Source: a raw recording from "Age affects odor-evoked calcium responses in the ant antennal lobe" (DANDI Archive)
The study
The authors image odour-evoked calcium in the antennal lobe of living clonal raider ants (Ooceraea biroi), about two weeks old (nurse-like) or two months old (forager-like), to ask whether odour coding differs with age. Ants received five general odorants, two alarm pheromones, or paraffin oil solvent; odours were at 3% or 48%.

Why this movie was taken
It is one recording of that collection, not chosen for what it shows: a 15-day-old worker given 3% isopropanol, a general odorant. GCaMP6s in Orco-positive olfactory sensory neurons reports calcium in their axons in the glomeruli. Right antennal lobe, two-photon; up is lateral, right is anterior (picture may be rotated or mirrored). Top row: mean of 4 planes 25-70 µm deep; bottom: 4 planes 85-130 µm deep, with separate contrast. Left: fluorescence. Right: dF/F against the first 3 volumes (dark grey no change, brighter a rise, darker a fall). 40 volumes, 1.21 s apart, 0-47.18 s; odour triggered 2.4-7.4 s. Pixel 0.385 µm. Only 8 of 33 planes are used, so some glomeruli are missed. Planes were aligned in x and y; depth motion and bleaching remain and can cause mottling, flicker or dimming.

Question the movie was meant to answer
Does calcium in the glomeruli change around the isopropanol stimulus in this young ant, and if so where, when and in which direction?

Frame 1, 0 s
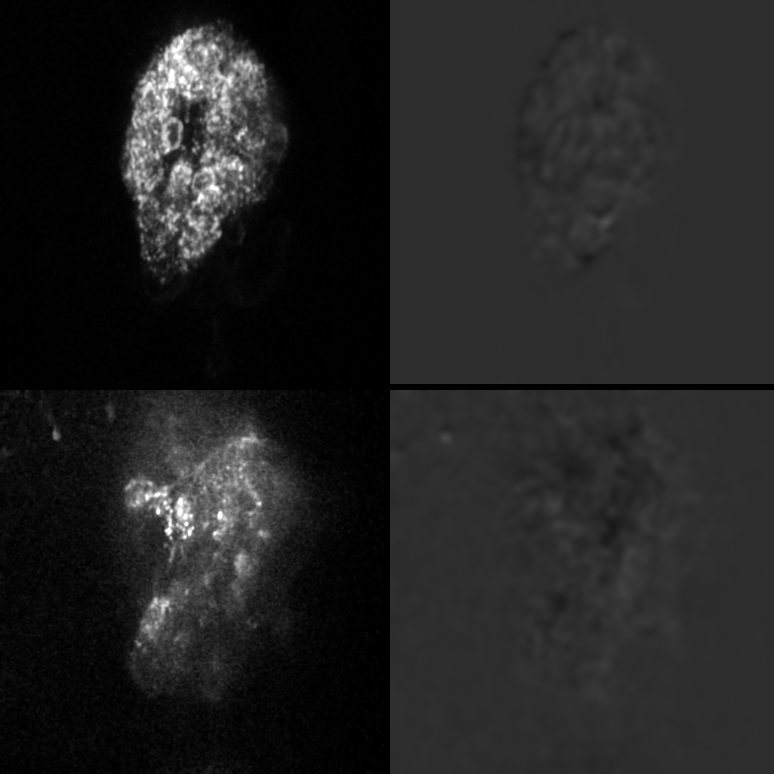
The antennal lobe is the ant's first olfactory relay. Olfactory sensory neurons (OSNs) in the antenna, each typically expressing one odorant receptor together with the co-receptor Orco, send axons here. Axons sharing a receptor generally converge on one glomerulus, where they contact projection neurons and local interneurons. When an odorant opens the receptor-Orco channels, the OSNs spike and calcium enters their terminals, so GCaMP6s brightens. Input can also fall, through receptor inhibition or, at the terminals, presynaptic inhibition. Isopropanol at 3% will test which glomeruli, if any, receive a changed input.

At 0 s the odour has not been triggered and the lobe is at rest. OSN terminals already fluoresce, which reflects indicator expression and resting calcium and does not by itself indicate firing. In the shallow planes they fill tightly packed, granular glomeruli, some outlined as rings, around a dim central gap that is probably poor in Orco-positive terminals. Deeper, labelling is sparser, with coarse bright clusters beside one edge that may be axon bundles or dense terminals. The dF/F maps are nearly flat, with only faint mottling that matches no whole glomerulus. This volume is part of its own baseline, so flatness is partly built in and cannot exclude slow spontaneous activity.

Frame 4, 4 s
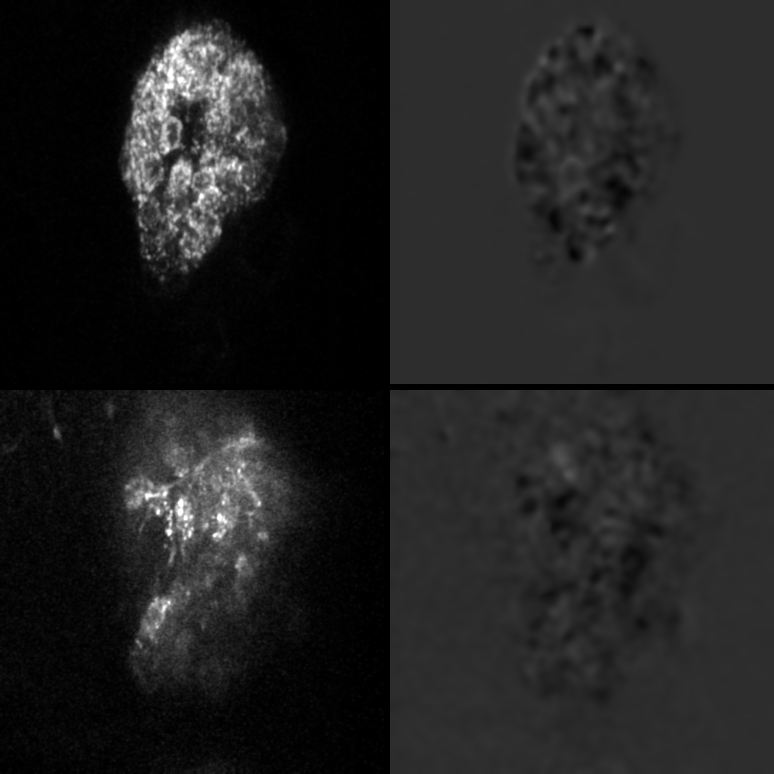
About 1.2 s after the odour trigger, the OSN terminals show no clear isopropanol response in the shallow glomeruli. Calcium entering one receptor's terminals should brighten a whole glomerulus, but dF/F instead breaks into fine, mostly dark mottling across both depths, without following glomerular borders. Widespread presynaptic inhibition could lower terminal calcium, but a small depth shift of the lobe explains the pattern better: faint outlines medial to the shallow lobe disappear as the mottling starts. This is also the first volume outside the baseline, so part of the jump from the flat maps is built in.

Two deep candidates stand out. A small rounded patch of terminals just lateral to the coarse bright clusters has brightened by about 10%. In this ant's other isopropanol trial and its 3-hexanone trial the same patch also rises at 4 s, by about 40% and for no more than two or three volumes, so the rise is not specific to isopropanol; movement, or a reaction to the trigger itself, would fit. The posterior coarse clusters are already about 10% down. Their fall begins by 2.4 s, in the volume that starts with the trigger, so it is probably too early to be caused by odour.

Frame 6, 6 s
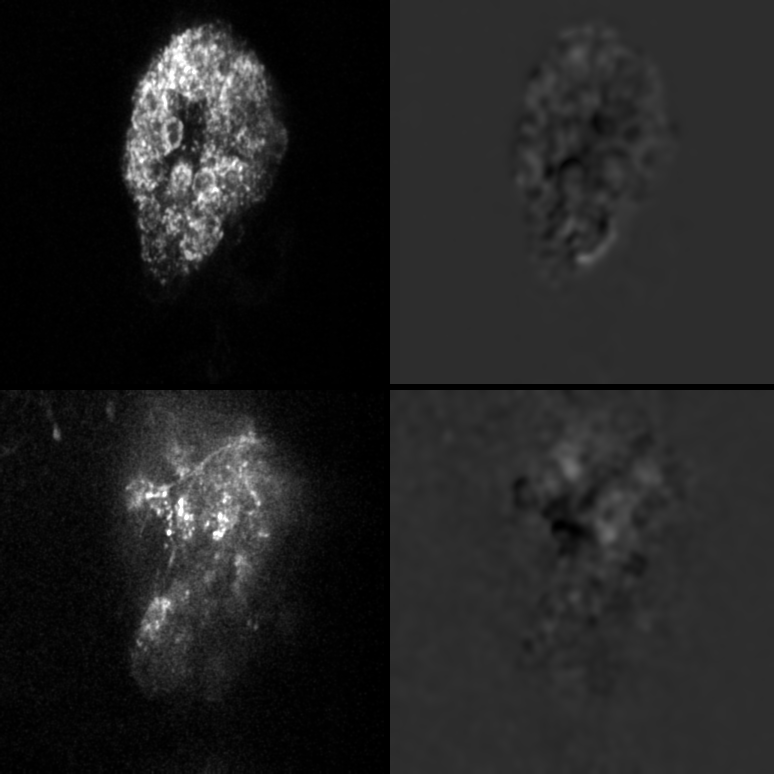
The isopropanol response, if there is one, is confined to a few deep groups of OSN terminals. The rounded patch lateral to the coarse bright clusters has stayed raised for three volumes, strongest at about 5 s, so it is unlikely to be single-frame noise. A second group, around the more anterior clusters, rose at 5 s and persists at 6 s, when a weaker third patch appears near the anterior edge. Odour-driven calcium entry in a few receptor channels would fit, but the lobe is still moving.

Beside these rises, the posterior coarse clusters have dimmed further. Presynaptic inhibition by local interneurons could lower terminal calcium there, but such neighbouring rises and falls also arise when bright terminals shift in depth.

The shallow glomeruli still show no whole-glomerulus response: the earlier dark mottling has largely eased, supporting movement over widespread inhibition, and the new thin crescent follows the lobe's medial border, as a displaced edge would.

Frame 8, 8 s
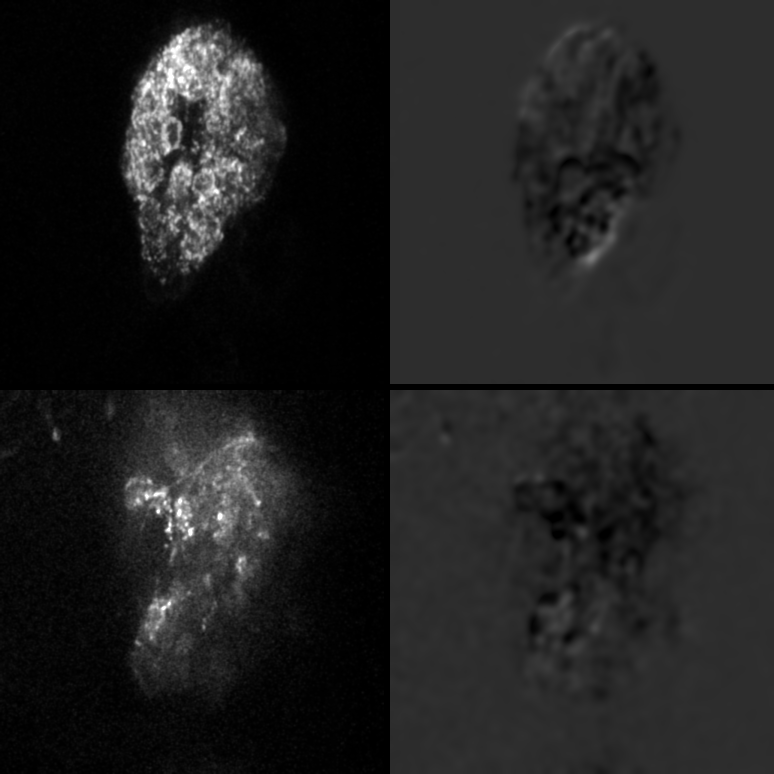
The deep candidate responses disappear together just as the odour trigger ends, probably because the lobe has moved. At 7 s, still within the trigger, the anterior terminal group and the weaker anterior-edge patch remain raised, while the first lateral patch fades. By 8 s, about 1 s after the trigger ended, all three are at or below baseline. OSN firing may stop when odour clears, but GCaMP6s usually unbinds calcium over a second or more, so a shared drop this complete within one volume is hard to explain by calcium alone. The timing is also opposite to a proven response: in this ant's 3-hexanone trial the deep terminals begin to rise about 4 s after the trigger, are nearly doubled at 8 s and keep rising after the trigger ends.

Tissue displacement fits better: the anterior clusters lose bright spots, the axon-like strand changes its outline, and the medial terminal group gains a sharper edge with paired light and dark rims. The shallow glomeruli show the same signature, with dark outlines and a bright crescent along the medial border. At 7 s their pattern resembles the one at 5 s, so the lobe had probably returned briefly to a position it held during the rise.

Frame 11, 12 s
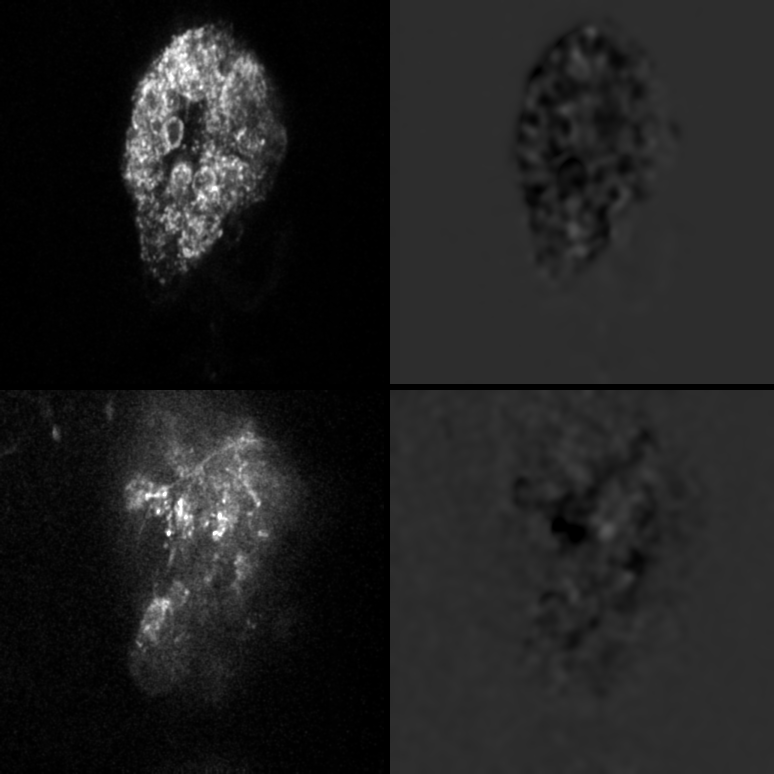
The deep OSN terminals show no rise in the seconds when a real response should be growing, which further weakens the case for an isopropanol response. In this ant's 3-hexanone trial the deep terminals more than doubled by 10-12 s; the same region here stays about 7-9% below baseline. At 10 s the deep terminals are mostly dim. At 11 s, about 3.5 s after the trigger ended, the patch lateral to the coarse clusters is weakly raised again, and by 12 s a few anterior spots are raised while the posterior clusters beside them are about 27% down. Lingering odour or an OFF response could raise terminal calcium late, but bright spots reappear in the anterior clusters as the axon-like strand changes its outline, so the lobe has probably moved back toward its position during the trigger.

In the shallow glomeruli the medial crescent is gone by 10 s, too quickly for a lasting change in the terminals. Dark mottling marks the same places at 10 and 12 s and nearly vanishes between them. It is not the 4 s pattern: many places that were darker then are now lighter and the reverse, as a shift of the lobe in the other direction would produce. Bleaching may add to the dimming, but neither excitation nor inhibition by isopropanol is clearly shown.

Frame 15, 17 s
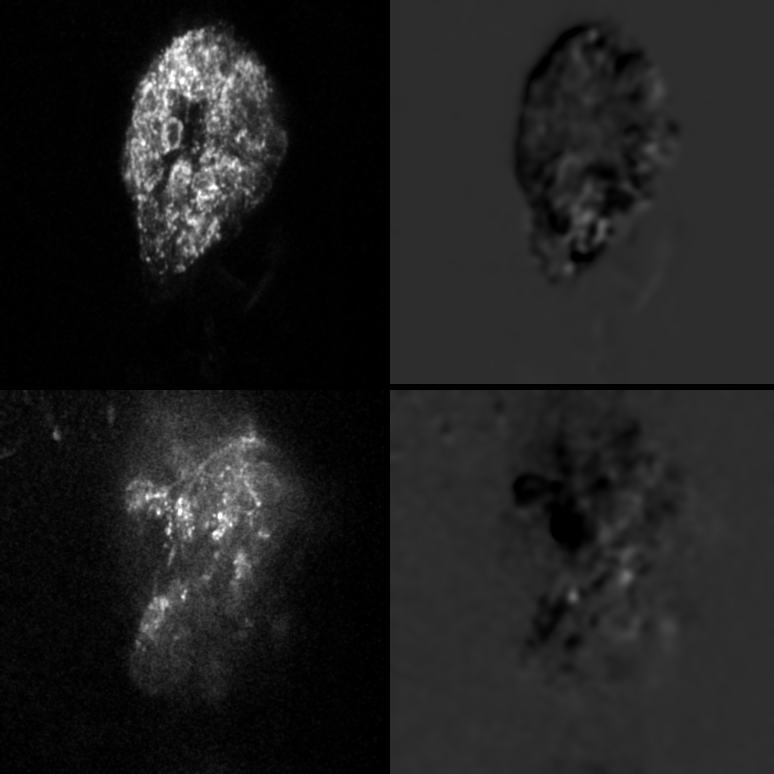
The lobe settles from 13 s into a displaced position much like the one it held at 5 and 7 s, and nothing in this interval can be tied to isopropanol. In the deep planes the lateral patch and the anterior terminals peak at about 13 s, roughly 6 s after the trigger ended. The lateral patch is gone by 16 s and the anterior group has nearly faded by 17 s. Late OSN firing could do this, but the patches return together with the lobe position in which they first appeared, which favours movement.

The posterior clusters behave differently: their fall deepens from about 27% at 12 s to about 34% at 17 s, in a rounded, strongly dark area, and by 16-17 s the most posterior knob has dimmed too. Sustained presynaptic inhibition or falling OSN input could lower calcium here, and this is the best candidate for a decrease, although it began with the trigger rather than after odour arrival. Bleaching alone would be less local. Small spots of terminals sharpen medially at 16-17 s while the medial group dims, so the deep planes are probably still tilting.

In the shallow planes, a ringed glomerulus medial to the central gap loses its outline, a faint strand appears beyond the lobe's medial edge, and the lateral-posterior rim darkens, so different tissue is being sampled.

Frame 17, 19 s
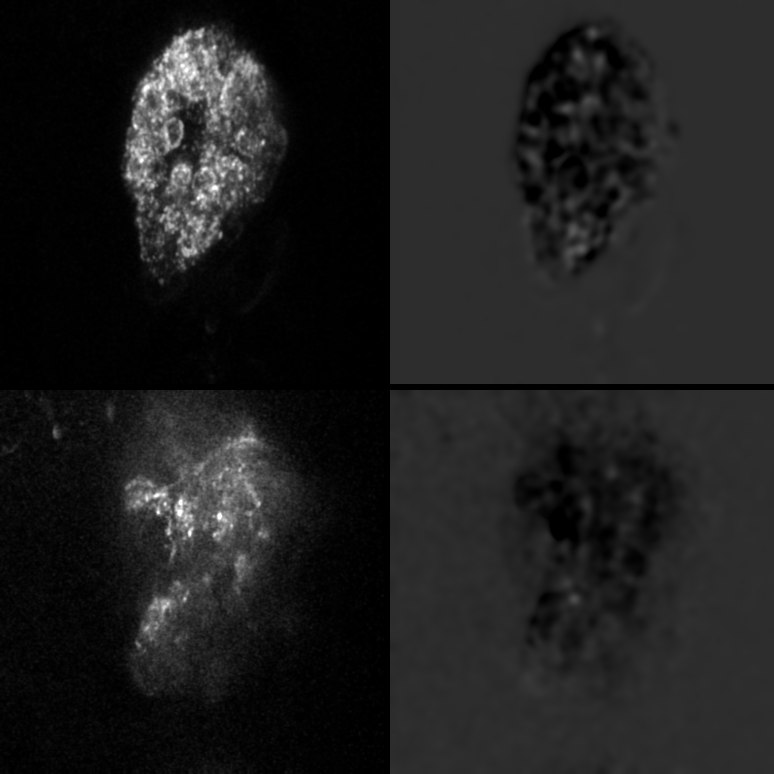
The lobe moves again between 18 and 19 s, about 12 s after the trigger ended, and no OSN group gives a late isopropanol response. At 18 s the anterior deep terminals are at most weakly raised, but by 19 s they are below baseline. Much of the deep lobe is now about 15% dim. In the shallow planes, the rim of the glomerulus medial to the central gap is lighter at 18 s and dark at 19 s, when coarse dark mottling covers the lobe without filling whole glomeruli. This closely repeats the 12 s pattern and is roughly the reverse of the 4 s one. The lobe is therefore probably moving back and forth between two displaced positions, and terminals change sign with it.

The posterior clusters remain the best candidate for reduced calcium. They stay about a third below baseline through the move, while the neighbouring anterior terminals drop by some 10-15%. The knob is less convincing: its dimming eases at 18 s and returns at 19 s, as terminals shifting through the imaged planes would do. Bleaching may contribute to the broad dimming, but not to its sudden local reversals.

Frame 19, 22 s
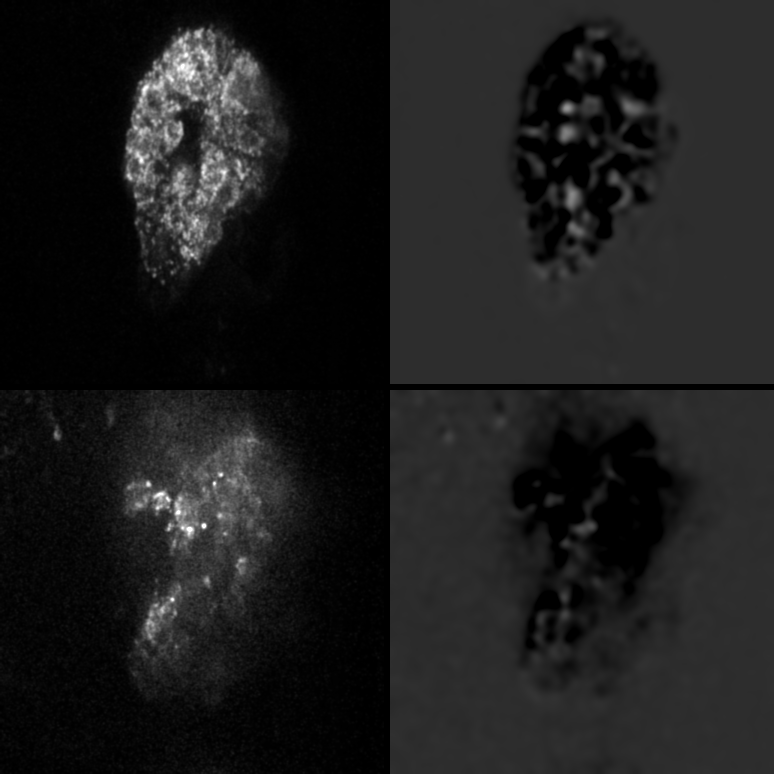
The antennal lobe has made its largest displacement so far, about 13-15 s after the isopropanol trigger ended, so the strong dF/F changes probably show different tissue rather than altered OSN input. The deep terminals darken first, at 21 s. By 22 s most of the deep lobe is below baseline, the lateral axon-like strand has faded and new bright spots appear. The shallow glomeruli follow at 22 s, breaking into a coarse mosaic of falls and small rises that extends the 19 s pattern.

The small ringed glomerulus posterior to the central gap is the clearest evidence: its hollow centre brightens from under half to about four-fifths of its rim, producing a local dF/F rise. In honeybee workers, stained OSN branches lie mainly in the outer region of a glomerulus (PMC4148592). If ants are similar, the imaging planes have probably moved from its core toward its cap. Widespread presynaptic inhibition could dim terminals, but would not rearrange them. The posterior clusters now read only about 20% down while their neighbours lose about 40%, so their value here mixes in other tissue and says little about calcium.

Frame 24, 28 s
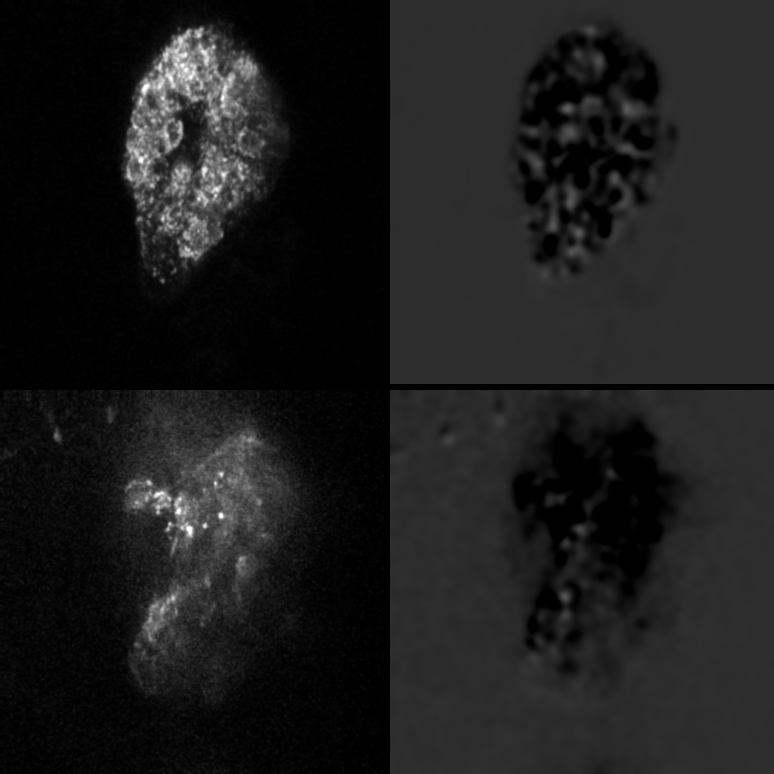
The antennal lobe stays near its displaced position, 15-20 s after the isopropanol trigger ended, and no group of OSN terminals begins a new response. The deep terminals remain mostly below baseline, and much the same small raised spots persist between them. Persistence alone does not exclude calcium: in this ant's 3-hexanone trial the deep terminals stayed raised for more than 30 s. But those rose within seconds of the trigger, whereas this broad drop began about 13 s after it ended, just as the labelled structures rearranged. A held depth shift is therefore more likely, with bleaching probably adding a slower loss.

The shallow lobe is not quite still. The ringed glomerulus posterior to the central gap regains much of its hollow centre by 28 s, and its local dF/F rise weakens as it does so. A second ring becomes clearer anterior to the gap, and a rounded glomerulus gains a clearer border near the medial end. This link between outline and signal supports reading that rise as displaced terminals. Because most other terminals stay dim, the lobe has probably tilted or only partly moved back.

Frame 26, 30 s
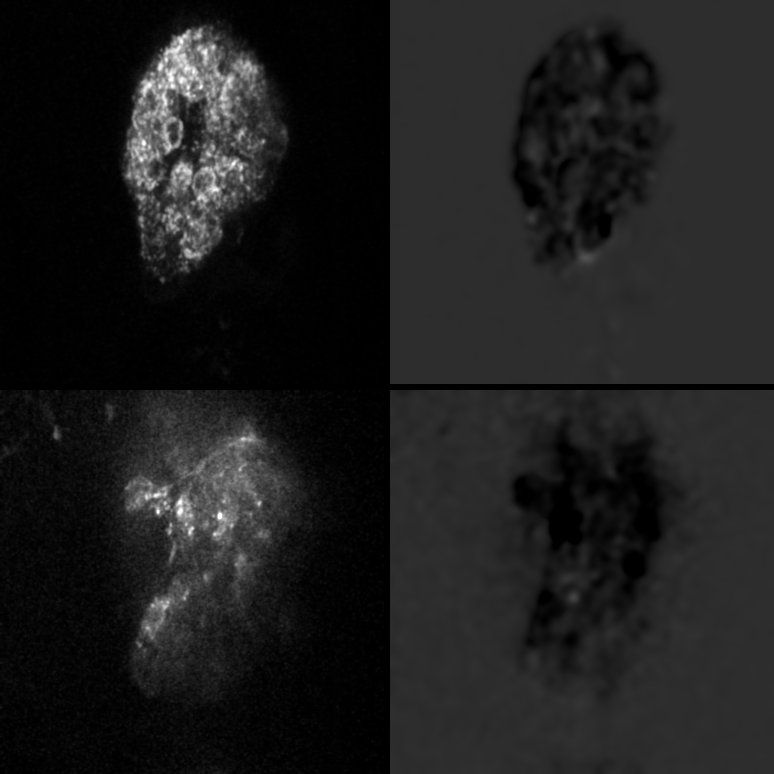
The antennal lobe moves most of the way back toward its baseline position, about 22 s after the isopropanol trigger ended, and much of the apparent loss of OSN calcium reverses with it. The deep planes begin to recover at 29 s. By 30 s the axon-like strand again traces the lateral edge, the anterior terminals reappear and the broad dimming eases. In the shallow lobe, the glomerulus medial to the central gap regains its ringed outline, the ring anterior to the gap fades, and the coarse mosaic collapses within one volume. Release from presynaptic inhibition could restore calcium, but would not exchange which glomeruli appear as rings, so this strengthens the displacement reading.

What remains is a milder dimming of both depths, about 15% shallow and 20% deep, to which bleaching probably contributes. It is strongest in the deep posterior clusters, now about 40% down, and in compact terminal groups along the anterior rim, about 25-30% down; the posterior knob shares only the general loss. The posterior clusters have thus become dimmer than before the large displacement, although the lobe has mostly returned. Residual tilt could still explain part of this, and a slow fall in terminal calcium cannot be excluded, though nothing ties it to odour.

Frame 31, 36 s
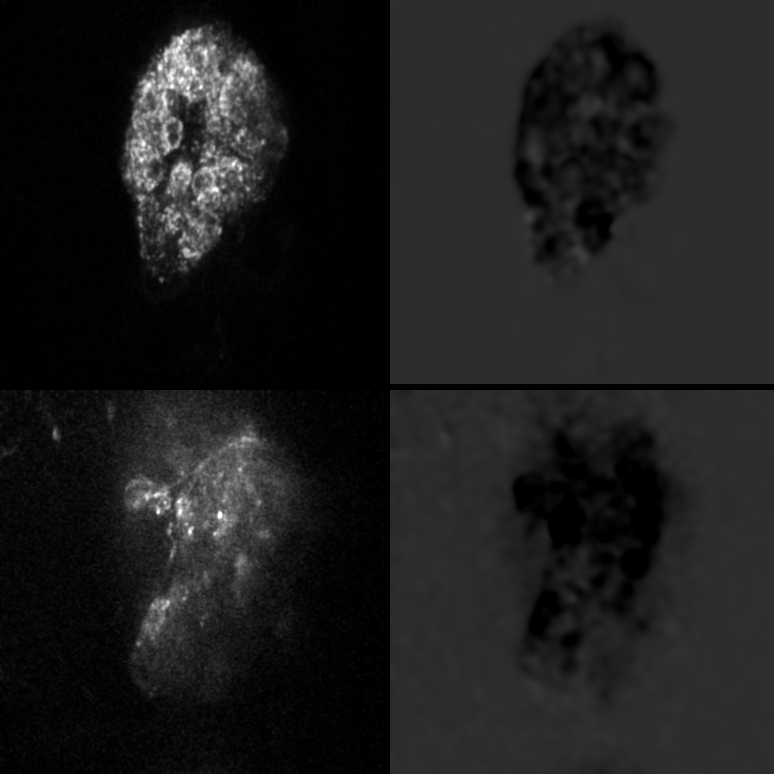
The antennal lobe stays close to its baseline position for most of this interval and makes only a slight displacement about 28 s after the isopropanol trigger ended; no OSN group begins a response. From 31 to 34 s the shallow glomeruli stay fairly steady and mildly dim, a loss to which bleaching probably contributes. At 35 s a weak dark mosaic returns, partly outlining the ring anterior to the central gap, as a shifted glomerular shell would.

By 36 s the mosaic has eased, but a glomerulus-sized patch near the lobe's medial-anterior edge is strongly dark. Local presynaptic inhibition could lower its terminal calcium, but this area was already dark at 30 s, largely recovered at 31 s and dimmed again at 33 s. Such rapid reversals, with its rounded border now less distinct, favour movement.

The deep terminals darken a little further by 35-36 s, from about 20% to 24% below baseline. Two losses keep growing while the lobe is nearly still: the posterior clusters reach about 45% down, and the medial group goes from about 20% to 30% down by 35 s, then partly recovers. Slow bleaching or residual tilt may contribute, but a local fall in terminal calcium is becoming a serious alternative for the posterior clusters.

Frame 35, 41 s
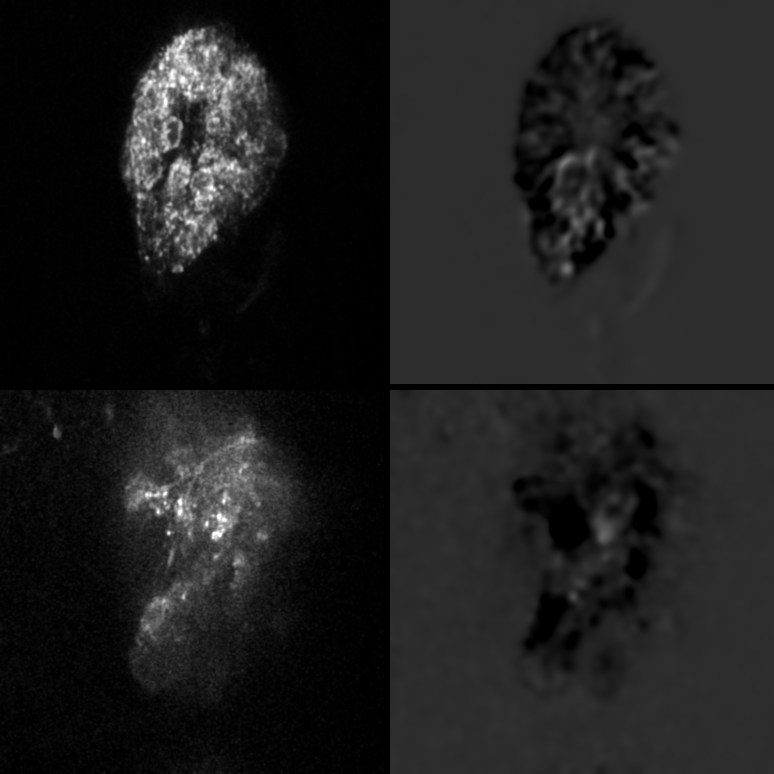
The antennal lobe repeats its two displaced positions, about 30-34 s after the isopropanol trigger ended. At 38-39 s the shallow glomeruli take up a dark mosaic like that of 19-28 s; it softens at 40 s as the lobe partly returns. At 41 s the lobe jumps to a position resembling that of 13-18 s: fine rises and falls appear together, streaking outward around the central gap and cutting across glomeruli, and the faint strand reappears beyond the medial edge. Odour-driven OSN input should fill whole glomeruli, so rotation, tilt or a depth shift is more likely. The medial-anterior dark patch from 36 s breaks up, supporting movement over local inhibition.

The deep terminals recover from 40 s, and at 41 s part of the anterior group is again above baseline as bright spots reappear in its clusters. Because these terminals brighten whenever the lobe takes this position, their rise at 5-7 s is further weakened as an isopropanol response. The posterior clusters do not follow: they are now about 50% down, against about 30% at 13-17 s in a similar position, while the anterior spots are as bright as before. Reversible movement alone explains this poorly, so a local loss of calcium or of indicator fluorescence is likely, although incomplete matching of the two positions remains a caution.

